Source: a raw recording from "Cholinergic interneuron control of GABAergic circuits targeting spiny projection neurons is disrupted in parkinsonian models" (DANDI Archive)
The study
The authors compare striatal circuits in healthy mice and Parkinson's disease model mice, asking how cholinergic interneurons, which release acetylcholine, control the GABAergic interneurons that regulate spiny projection neurons.

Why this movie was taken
It is one of many repeated trials imaging electrically evoked acetylcholine release in control and model mice; it was not chosen for what it shows. This is a model mouse (male C57BL/6; keywords include dopamine depletion), mouse 1 of its group, slice 4, field 4, trial 2. A live 280 µm sagittal slice of striatum is imaged by two-photon at 920 nm. GRAB-ACh3.0 is a membrane sensor that brightens when it binds extracellular acetylcholine. Left: fluorescence, fixed linear contrast. Right: dF/F against the 3 s before the pulse, from -20% (black) to +150% (white). The field is a disc 50 µm across; black corners and central dot are unscanned. There are 231 frames, about 51 ms apart, from 0 to 11.82 s. One electrical pulse is logged at 4.95 s, from a bipolar electrode outside the field. Frames are smoothed over three time points and in space; motion and bleaching are uncorrected, and fine flicker is photon noise. Any drug present in this trial is not stated.

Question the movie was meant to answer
Does the acetylcholine signal change around a single electrical pulse in this field, and if so when, where, how much and for how long?

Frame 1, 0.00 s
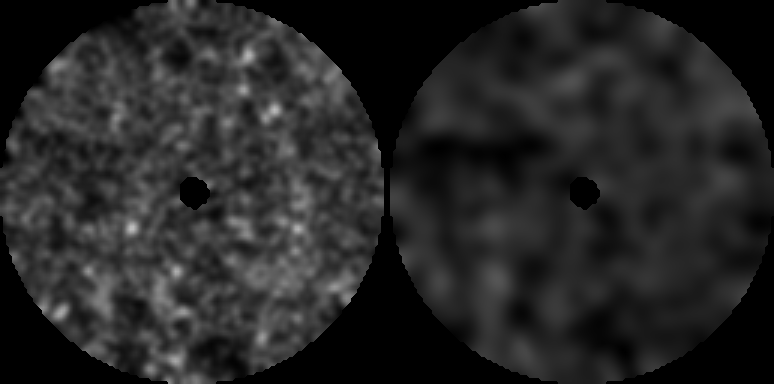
This field is striatal neuropil, a dense mesh of dendrites and axons in which sparse cholinergic interneurons supply most of the acetylcholine through enormously branched axons. In other slice work, these cells often fire spontaneously, acetylcholinesterase clears what they release within a fraction of a second or so, and muscarinic autoreceptors and dopamine D2 receptors restrain further release. Dopamine loss, modelled in this mouse, weakens the D2 brake and can alter the others. GRAB-ACh3.0, built on a muscarinic receptor, reports extracellular acetylcholine at the membranes carrying it. The coming pulse should depolarise cholinergic axons directly, and perhaps also recruit them through other fibres, testing how much they release and how fast it is cleared.

Nearly 5 s before the pulse, the tissue appears to be at rest. The sensor shows a fine-grained mesh with a few brighter puncta, as expected of labelled thin processes, and small dark gaps that are probably unlabelled cell parts or fibres. Relative to baseline, acetylcholine signal sits near zero throughout, with shallow patches either side and a darker band left of centre. One frame cannot separate such patches from photon noise or slight motion, so they are not evidence of local release; nor does zero dF/F mean no acetylcholine, since any steady tone is absorbed into the baseline.

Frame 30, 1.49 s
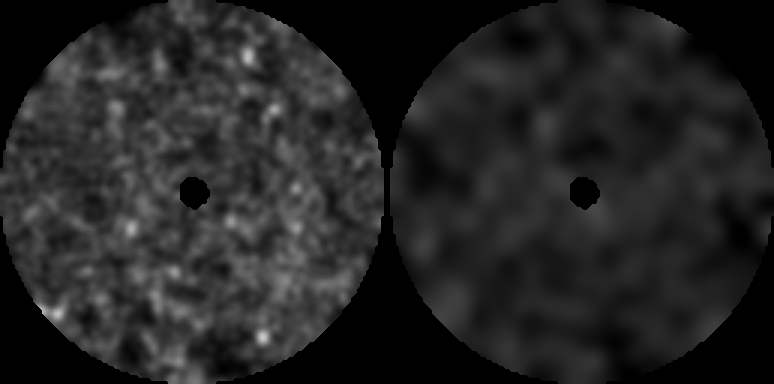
The striatal neuropil stays at rest: no field-wide rise in acetylcholine appears in these first 1.5 s, so there is no sign of cholinergic axons releasing together without stimulation. The dark band in the first frame is gone by 0.26 s, and a faint patch near the upper edge at 1.23 s is gone by 1.49 s. Neither recurs in place, which supports reading them as noise rather than local changes in transmitter. Several sensor puncta do keep their positions, so they are probably real membrane structures rich in sensor, not release sites.

The interneurons may still be firing. Unsynchronised spikes, cleared quickly by acetylcholinesterase, could give a low, steady tone or changes too small to see here. The field average does slip slowly, from about 4% dF/F in the first second to about 2%. A smooth loss this small is probably bleaching or slow focus drift rather than falling acetylcholine tone, and it means the baseline is not perfectly flat.

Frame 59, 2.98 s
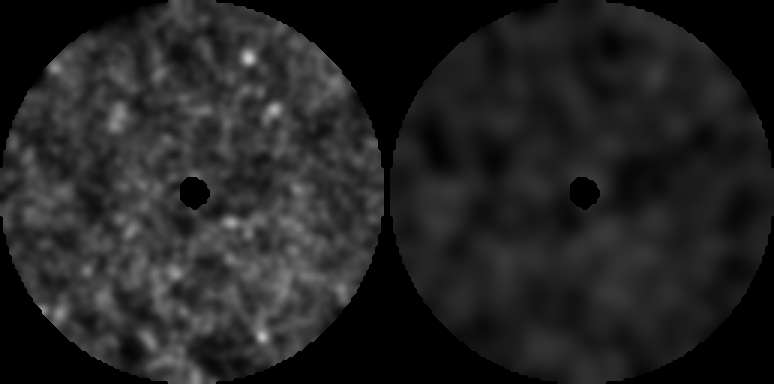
The striatal neuropil is still at rest, and the acetylcholine signal stays near zero across the field up to about 2 s before the pulse. Two faint patches at 1.75 s, one left of centre and one near the lower edge, are gone by 2.00 s and do not return, so they are no more than flicker. The same sensor-rich puncta keep their places, so the tissue is not shifting much.

In other slice work, GRAB-ACh3.0 signals from synchronous release usually take several hundred milliseconds or more to decay, so a large spontaneous burst would probably have left a trace between these samples. None is seen, although scattered single spikes of cholinergic interneurons could pass undetected. From about 1.95 s the frames fall within the baseline window, so their average near zero is partly built in. What they add is the lack of any coordinated rise or fall around that average.

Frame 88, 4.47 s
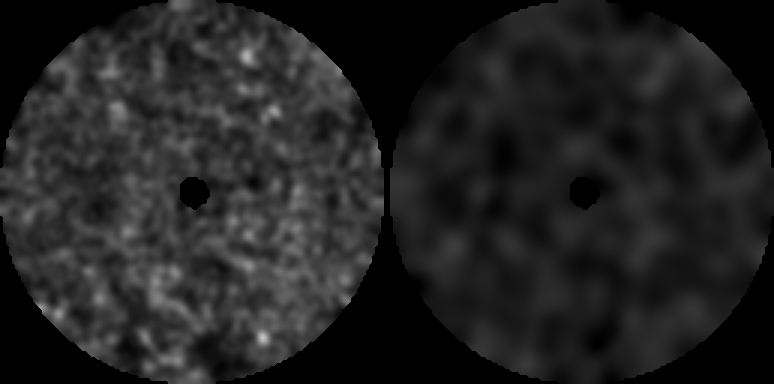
The striatal neuropil stays at rest until about half a second before the pulse, with no coordinated rise or fall in acetylcholine. A dark area low on the left at 3.70 s is gone by 3.96 s, and other light and dark patches shift between samples, so they remain within the flicker. The brightest sensor puncta still hold their places.

This quiet matters for what follows. In other slice work, striatal acetylcholine release depresses strongly after a preceding stimulus, through autoreceptors and probably vesicle depletion. With no large burst seen here, the pulse should reach cholinergic axons that have not just released together, although ongoing single spikes may still hold them partly depressed. The frames cannot show how strong that restraint is in this dopamine-depleted tissue. A later rise across the field, well beyond this flicker and starting at the pulse, could be attributed to evoked release.

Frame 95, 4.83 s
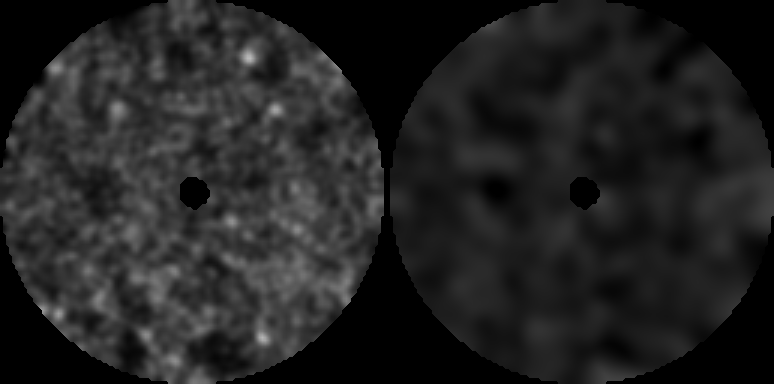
The striatal neuropil is still at rest about 0.1 s before the pulse, with no field-wide rise in acetylcholine and so no sign that cholinergic axons have begun releasing together. Even with smoothing over three time points, the 4.83 s frame draws only on tissue before the pulse, so it serves as a last resting reference.

A faint, shifting patch of higher dF/F lies near the right edge from about 4.63 to 4.83 s. Smoothing makes flicker linger across neighbouring frames, and the patch is no stronger than earlier ones, so it is probably noise. A few spontaneous spikes in a nearby cholinergic axon could in principle raise acetylcholine locally like this, but the frames cannot show that. The main sensor-rich puncta keep their places, so the slice remains stable, and a prompt rise well above this flicker after 4.95 s would point to evoked release.

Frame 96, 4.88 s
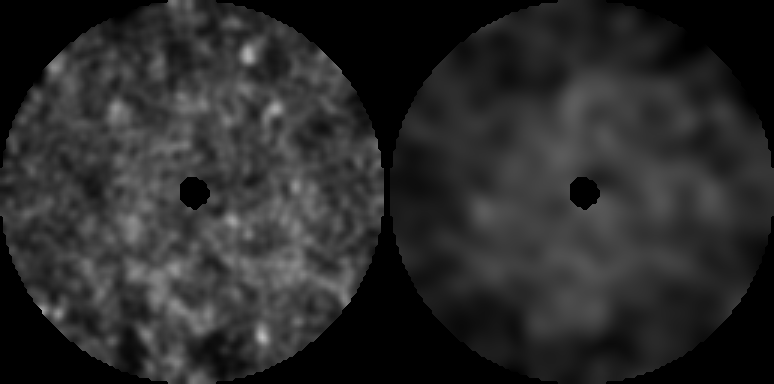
Cholinergic axons appear to be starting a synchronised release of acetylcholine. The sensor signal rises from near zero to roughly 20-25% dF/F across the middle of the field, in one step and over far more neuropil than any earlier flicker. The puncta also begin to slip, together and along one axis, by about 0.2 µm in this average. A slip that small would trade brightness between neighbouring structures rather than brighten the whole mesh, so movement does not explain the rise.

Although labelled just before the 4.95 s pulse, this frame is averaged with the next, whose scan probably spans the pulse. The rise is therefore better read as evoked release leaking backward in time than as spontaneous firing, and averaging would also dilute its size. The rim stays at zero, but if the disc is scanned in a spiral from the edge inward, the rim was simply sampled before the pulse, so this need not mark a central release site. A rise this broad would fit many axon varicosities releasing together. A brief stimulus artefact is not yet excluded; persistence and spread to the rim would argue against it.

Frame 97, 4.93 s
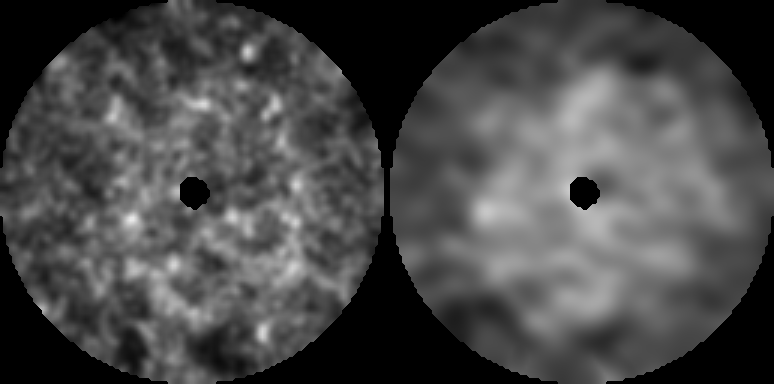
Cholinergic axons across this field are now releasing acetylcholine together. The sensor signal in the middle of the field climbs from about 20-25% to roughly 65-80% dF/F in one frame, and the rim follows to about 25%. At the same moment the slice jumps: every punctum moves the same way by about 0.7 µm. The whole mesh brightens as well as moving, and the field average is the same once structures are matched to their old positions, so transmitter is probably reaching sensor throughout the neuropil, as expected from many varicosities firing within milliseconds of one pulse. The jump is probably a mechanical jolt from the stimulus; nothing here shows its cause.

Smoothing still mixes pre- and post-pulse scans, so neither the true onset speed nor the peak can be read yet. The lagging rim fits the suggested inward scan order better than outward diffusion. The near-tripling in the centre and the rim's rise make a one-scan stimulus artefact less likely, though persistence must settle that. A spot left of centre nears 100%; it may lie near dense release sites, but displaced sensor-rich structures now also create false bright and dark patches.

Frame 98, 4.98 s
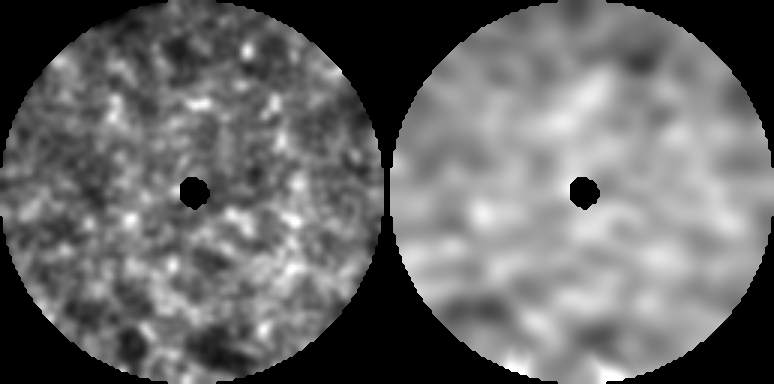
Acetylcholine is now raised across the whole field, as expected if cholinergic axons throughout this neuropil released together. The rim jumps from about 25% to roughly 75-80% dF/F in one frame, while the middle climbs more slowly to about 100%. This narrowing gap supports the earlier reading that the rim lagged because it was scanned before the pulse, rather than because transmitter diffused outward from a central source. Other fields in this study, in model and control mice, brighten in the same centre-first order, as a fixed scan order would predict.

The slice remains displaced by about 0.8 µm, so the spatial pattern has to be read with care. The spot left of centre, near 140%, is only modestly above its surroundings once structures are matched to their old positions. A strip above centre stays high, and patches low on the left and near the upper edge stay weak, at about 60% and 30%. The upper patch holds a bright punctum that barely brightens, so its sensor may lie inside the cell, out of reach of acetylcholine. The continued rise makes a brief stimulus artefact unlikely.

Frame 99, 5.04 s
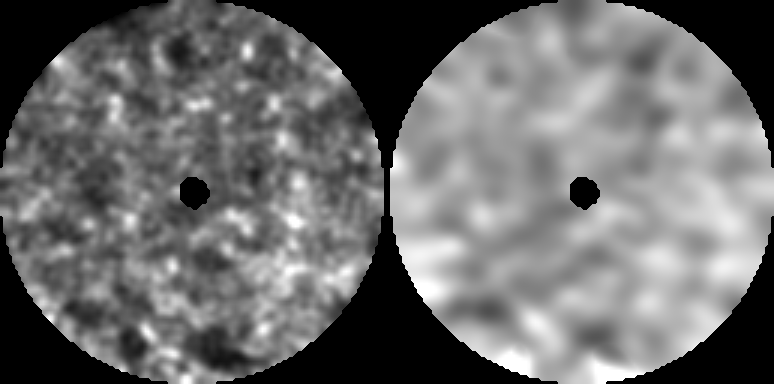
Acetylcholine is still high across the field, but its rise has ended in the middle: sensor signal there slips from about 100% to roughly 85-90% dF/F, and the spot left of centre weakens. This supports the earlier hint that the centre was nearing its peak, within about 100 ms of the pulse. Release from the cholinergic axons has probably passed its maximum, so removal by acetylcholinesterase and diffusion begins to outweigh it, while sensor unbinding sets a limit on how fast the signal can follow.

The rim instead keeps rising, to about 95-100%, close to the peak the middle reached one frame earlier, and the field average now stands highest, at about 90%. If the rim was scanned before the pulse, this is its first average free of resting scans, so the rise need not mean later release there. The lower edge reaches the 150% display limit mainly because the displaced slice has brought brighter tissue into that strip; allowing for the shift leaves it near the field average. The weak patches low on the left and near the upper edge persist after the same allowance, as expected of fixed differences in responsive sensor or release-site density.

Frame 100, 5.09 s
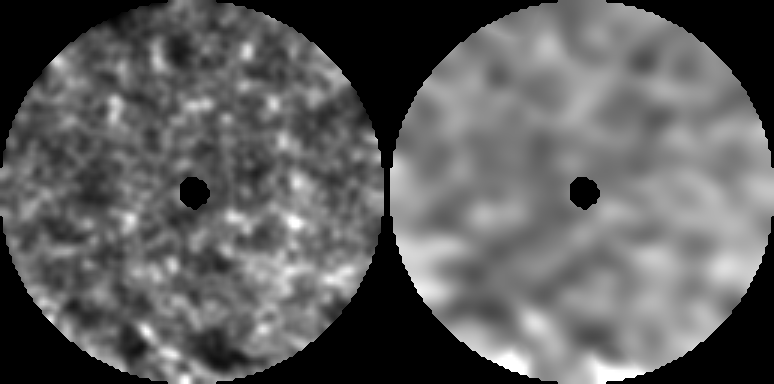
Acetylcholine is now falling across the field, so the small central dip in the last frame was the start of a real decay. Sensor signal in the middle drops from about 85-90% to roughly 65-70% dF/F, and the rim also falls, though it stays higher at about 75-85%. Release from the cholinergic axons has probably largely stopped, leaving acetylcholinesterase and diffusion to lower transmitter until the sensor unbinds.

The drop is about a fifth of the remaining central signal in one 51 ms step, so the sensor is able to follow the fall fairly quickly. The rim's higher value again fits its earlier place in each scan, which catches it at an earlier point on the same decay. The loss is spread over the field rather than confined to one scan, which argues against a brief stimulus artefact.

The spot left of centre fades with its surroundings. The lower edge remains near the display limit while the slice is still displaced by about 0.8 µm, so its brightness comes largely from shifted tissue, not from separate later release.

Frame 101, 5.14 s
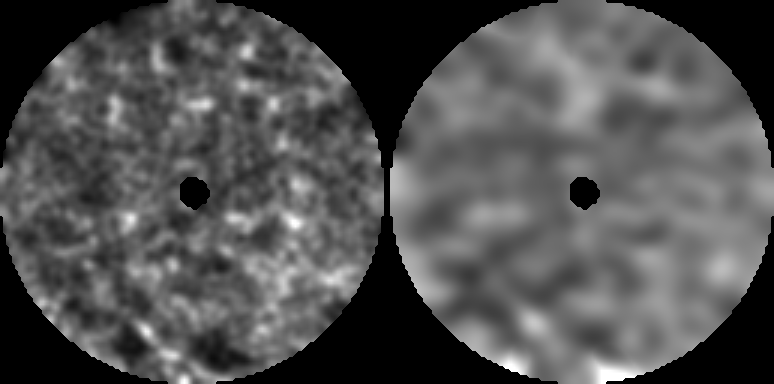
Acetylcholine keeps falling across the field at the same proportional rate: sensor signal in the middle goes from about 65-70% to roughly 52-55% dF/F, again losing about a fifth of what remained. A constant fraction per step is what one exponential process would give, so the smaller step does not mean that clearance has changed. This frame averages only scans from about 0.1 s or more after the pulse, so a brief stimulus artefact can no longer explain the signal. What remains is probably released acetylcholine being removed by acetylcholinesterase and diffusion, plus sensor that has not yet unbound.

The rim falls to about 58-65%, narrowing its gap with the middle, as expected if its earlier sampling puts it one step behind on the same decay. The strip above centre falls more slowly than its surroundings even when the slice's displacement is allowed for, consistent with local differences in sensor response or release-site density. The lower edge remains near the display limit, but mainly because displaced tissue lies there, so it is not evidence of prolonged release.

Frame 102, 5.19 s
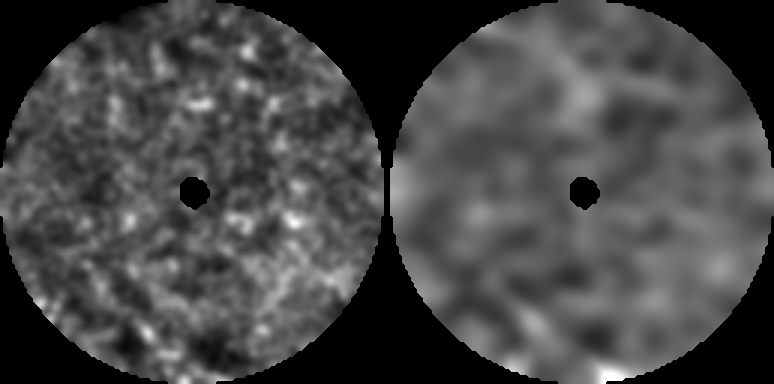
Acetylcholine keeps declining throughout the neuropil, with no sign of a second wave of release: sensor signal in the middle slips from about 52-55% to roughly 42% dF/F, and the rim to about 43-48%. Removal by acetylcholinesterase and diffusion, together with unbinding from the sensor, probably outweighs any continuing release from cholinergic axons. The signal still does not show how fast free transmitter disappears, because the sensor may lag behind it.

Less than half the peak remains about a quarter of a second after the pulse. The fall since the peak is close to a single exponential that halves about every 0.15 s, so the sensor must unbind at least about that fast here, and no stimulus artefact is needed to explain the early drop.

A patch above and right of centre darkens to about 10-20% in part because the slice is still displaced; allowing for this it is about half the field average. The strip above centre fades more slowly, at about twice the field average after the same allowance, which fits uneven responsive sensor or nearby release sites better than moving transmitter.

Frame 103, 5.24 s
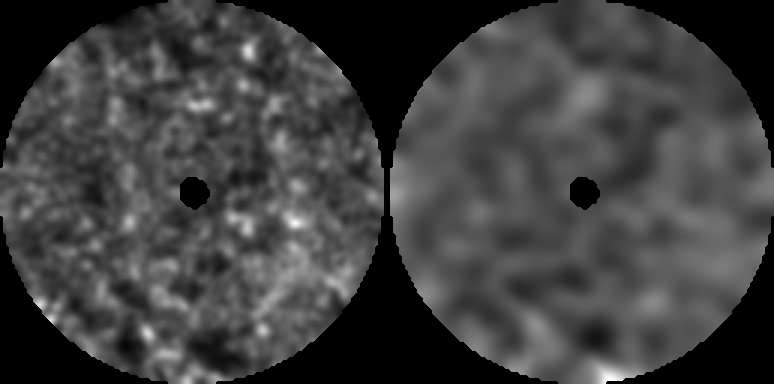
Acetylcholine continues to fall about 0.3 s after the pulse: sensor signal in the middle slips from about 42% to roughly 31-34% dF/F, and most of the rim to about 35-40%, still losing about a fifth per step. This steady proportion fits clearance by acetylcholinesterase and diffusion, plus sensor unbinding, with no renewed release large enough to reverse the decline. Sparse release from cholinergic interneurons that have resumed firing could still hide in this tail.

The rim and middle are now nearly level, so their earlier gap probably reflected sampling order more than longer release at the rim. The strip above centre fades to about 65-70%, roughly twice the field average, and remains so after allowing for the slice's displacement, which is still about 0.65 µm. That favours a fixed difference in responsive sensor or release-site density there. Smaller patches cannot be trusted while the tissue is shifted.

In other striatal work, acetylcholine excites some GABAergic interneurons through fast nicotinic receptors (PMC5477498). Any such drive here would probably be briefer than this sensor signal, but the frames cannot show it.

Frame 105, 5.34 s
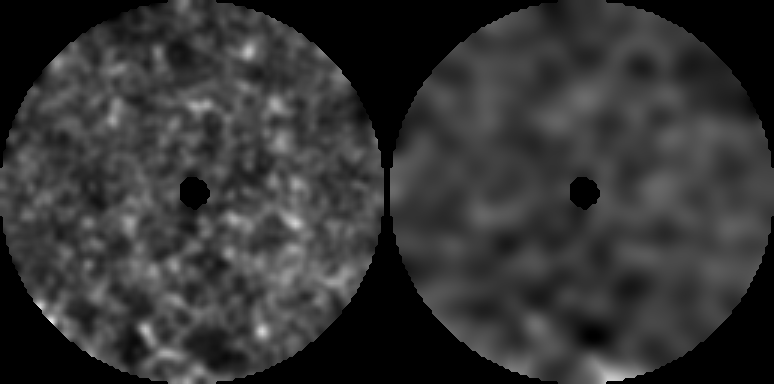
Acetylcholine signal keeps draining from the neuropil about 0.4 s after the pulse, with no sign of renewed synchronised release: the middle slips from about 31-34% to roughly 20-23% dF/F, and the rim to about 21-23%. The late fall probably combines clearance by acetylcholinesterase and diffusion with sensor unbinding, so free transmitter may already be nearer its resting level than the sensor suggests. Roughly a quarter of the peak remains.

The weak band right of centre has blended into its surroundings, so it was not a lasting difference. The strip above centre is still about twice the field average, and the patch low on the left about half of it. Much of the pattern at 5.04 s is still present, although these frames share no scans and the slice's displacement has been allowed for, so noise shared by averaging does not explain it; responsive sensor or release sites are probably uneven here. A dark spot near the lower edge falls below zero because a dim gap in the tissue has shifted over brighter baseline. Allowing for that it is near zero, so it is not strong evidence of unresponsive tissue.

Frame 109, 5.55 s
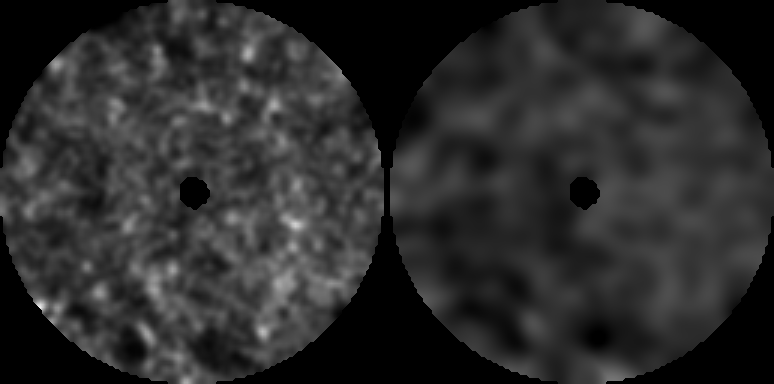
Acetylcholine signal is now nearing its resting level about 0.6 s after the pulse: in the middle it slips from about 20-23% to roughly 11-13% dF/F, with no step upward that would suggest a second synchronised release from cholinergic axons. Since about 5.40 s the fall has been slower than the early exponential, leaving a weak tail. Most transmitter has probably been cleared by acetylcholinesterase and diffusion while the last sensor unbinds. Low-level spontaneous firing could also contribute to this tail, but cannot be separated from it.

The recovery is uneven: neuropil low on the left is already near zero, while the right half averages about 15% against about 8% on the left. This gap has lasted since about 5.45 s, is several times the usual difference between the halves before the pulse, and survives allowing for the sideways shift. Local release or clearance could differ, but a change of focus in the still-displaced slice could also do this. The strip above centre remains about twice the field average. The bright lower edge has dimmed as the tissue slides back, now about 0.5 µm from its starting position.

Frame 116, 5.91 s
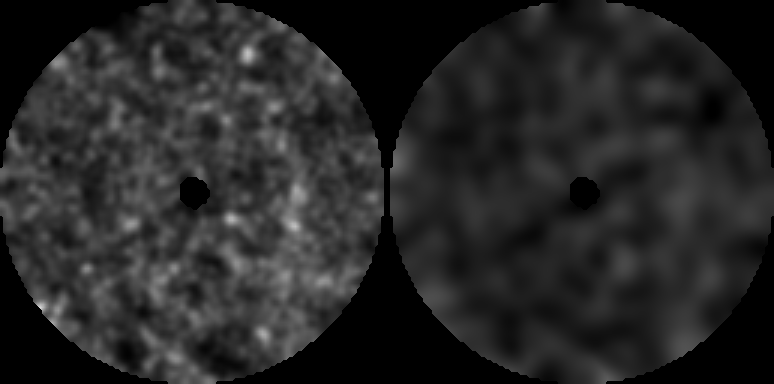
Acetylcholine signal has almost returned to its resting level about 1 s after the pulse: most of the neuropil now reads about 0-10% dF/F, averaging about 4%, down from about 11%. The slow last part of the decline probably reflects remaining sensor unbinding or low-level release, with free transmitter already near its resting level.

The right half, especially toward the lower right, keeps about 10-13% until about 5.81 s, then falls to about 6% by 5.91 s, still slightly above the left. The excess as a whole has lasted about half a second, longer than flicker, but its patches change shape and the slice is still about 0.4 µm out of place, so it does not establish longer release there. The dark spot near the lower edge blends in as the tissue slides back, as expected of a displacement effect.

In other slice work, cholinergic interneurons often pause after synchronous activation, and this pause is lost in parkinsonian mice made dyskinetic with L-DOPA (PMC12187130). The signal shows no field-wide dip below baseline, but a pause could be hidden by the sensor's tail, or the resting tone may be too low to reveal one.

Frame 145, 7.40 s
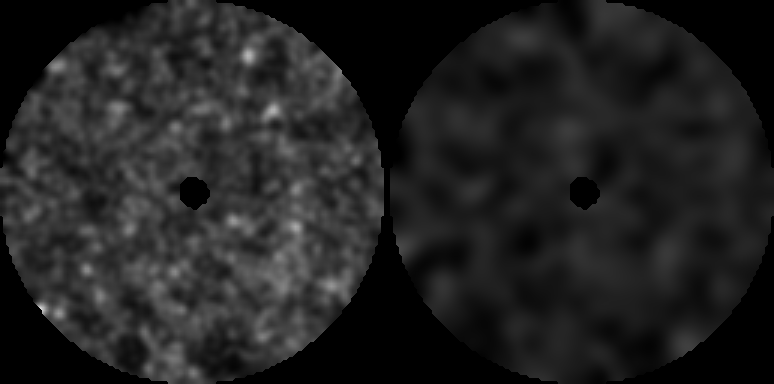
The striatal neuropil comes to rest from about 1 to 2.5 s after the pulse, with no second synchronised release from cholinergic axons. Acetylcholine signal eases from about 4% dF/F to just below zero. Against the slow downward drift present since the start, a weak tail of about 5% persists at 6.0-6.5 s and about 2% at 7.0-7.5 s, so the last recovery is slower than the main decay; slow sensor unbinding, low-level firing or an imperfect baseline could each account for it. A slight excess in the right half fades over the same period.

The puncta slide back toward their starting positions, from about 0.3 µm away at 6.0 s to about 0.1 µm by 7.4 s. The tissue therefore moved at the pulse and recovered over about 2 s, much more slowly than the main acetylcholine decay, so the two have different time courses. In other slice work, cholinergic interneurons can fire a rebound after a pause. With most of the sensor's tail gone, a strong, field-wide rebound or sustained dip should be easier to see, and neither appears. Unsynchronised firing, or a pause from a low resting tone, could still escape detection.

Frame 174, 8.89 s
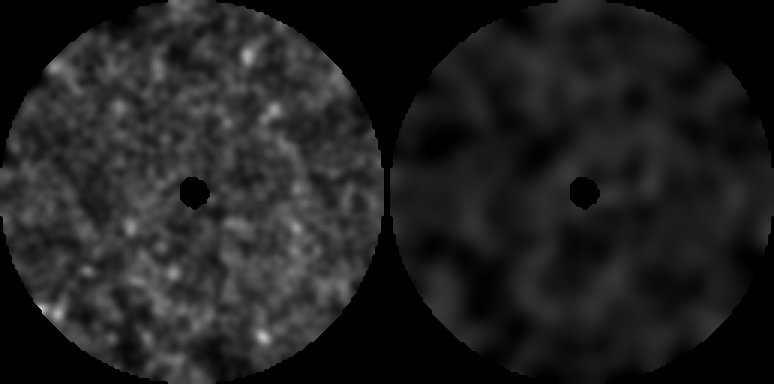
The striatal neuropil stays at rest from about 2.5 to 4 s after the pulse, with acetylcholine signal within a few percent of zero dF/F and no abrupt rise or dip. The single pulse therefore left no lasting change in acetylcholine tone that this sensor can resolve, and no late synchronised release followed. Unsynchronised firing of cholinergic interneurons could continue below the flicker.

The strongest local change, a brighter patch beside a darker one near the lower-left edge at 7.91 s, is gone by 8.12 s. A bright and dark pair lasting so briefly fits noise better than a local burst of release.

The main sensor-rich puncta are back within about 0.1 µm of their starting positions. The signal settles slightly below its pre-pulse level, at about -2% dF/F, continuing the slow slide seen before stimulation. That is probably bleaching or slow focus drift rather than a pause in release, and it is far too slow to explain the earlier decay.

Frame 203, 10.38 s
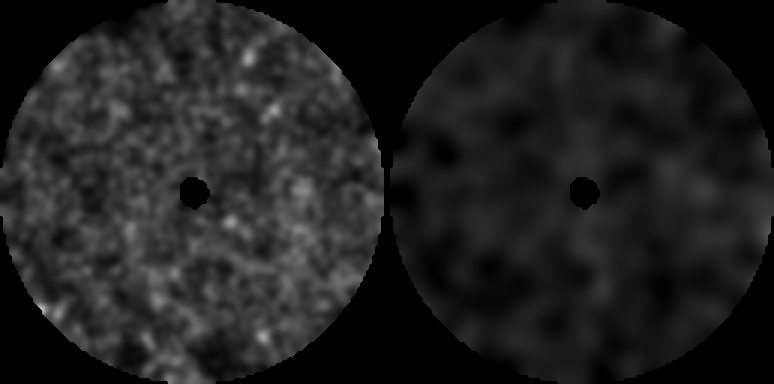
The striatal neuropil remains at rest from about 4 to 5.4 s after the pulse, with acetylcholine signal near zero dF/F and no field-wide rise or sustained dip. Cholinergic axons therefore show no late synchronised release, and acetylcholine has settled back to whatever tone preceded the pulse, as far as this sensor can resolve.

A faint patch just above and left of centre, at about 20% dF/F, appears at 9.15 s, fades by 9.40 s and returns in nearly the same place at 10.12 s. Spontaneous release from a nearby varicosity could do this, but the patch is no stronger than the flicker elsewhere, so the recurrence is probably chance.

The main sensor-rich puncta hold their places. Quiet alone does not show that the axons could release as strongly again: in other slice work, recovery from depression can take many seconds, and only a second pulse would test it.

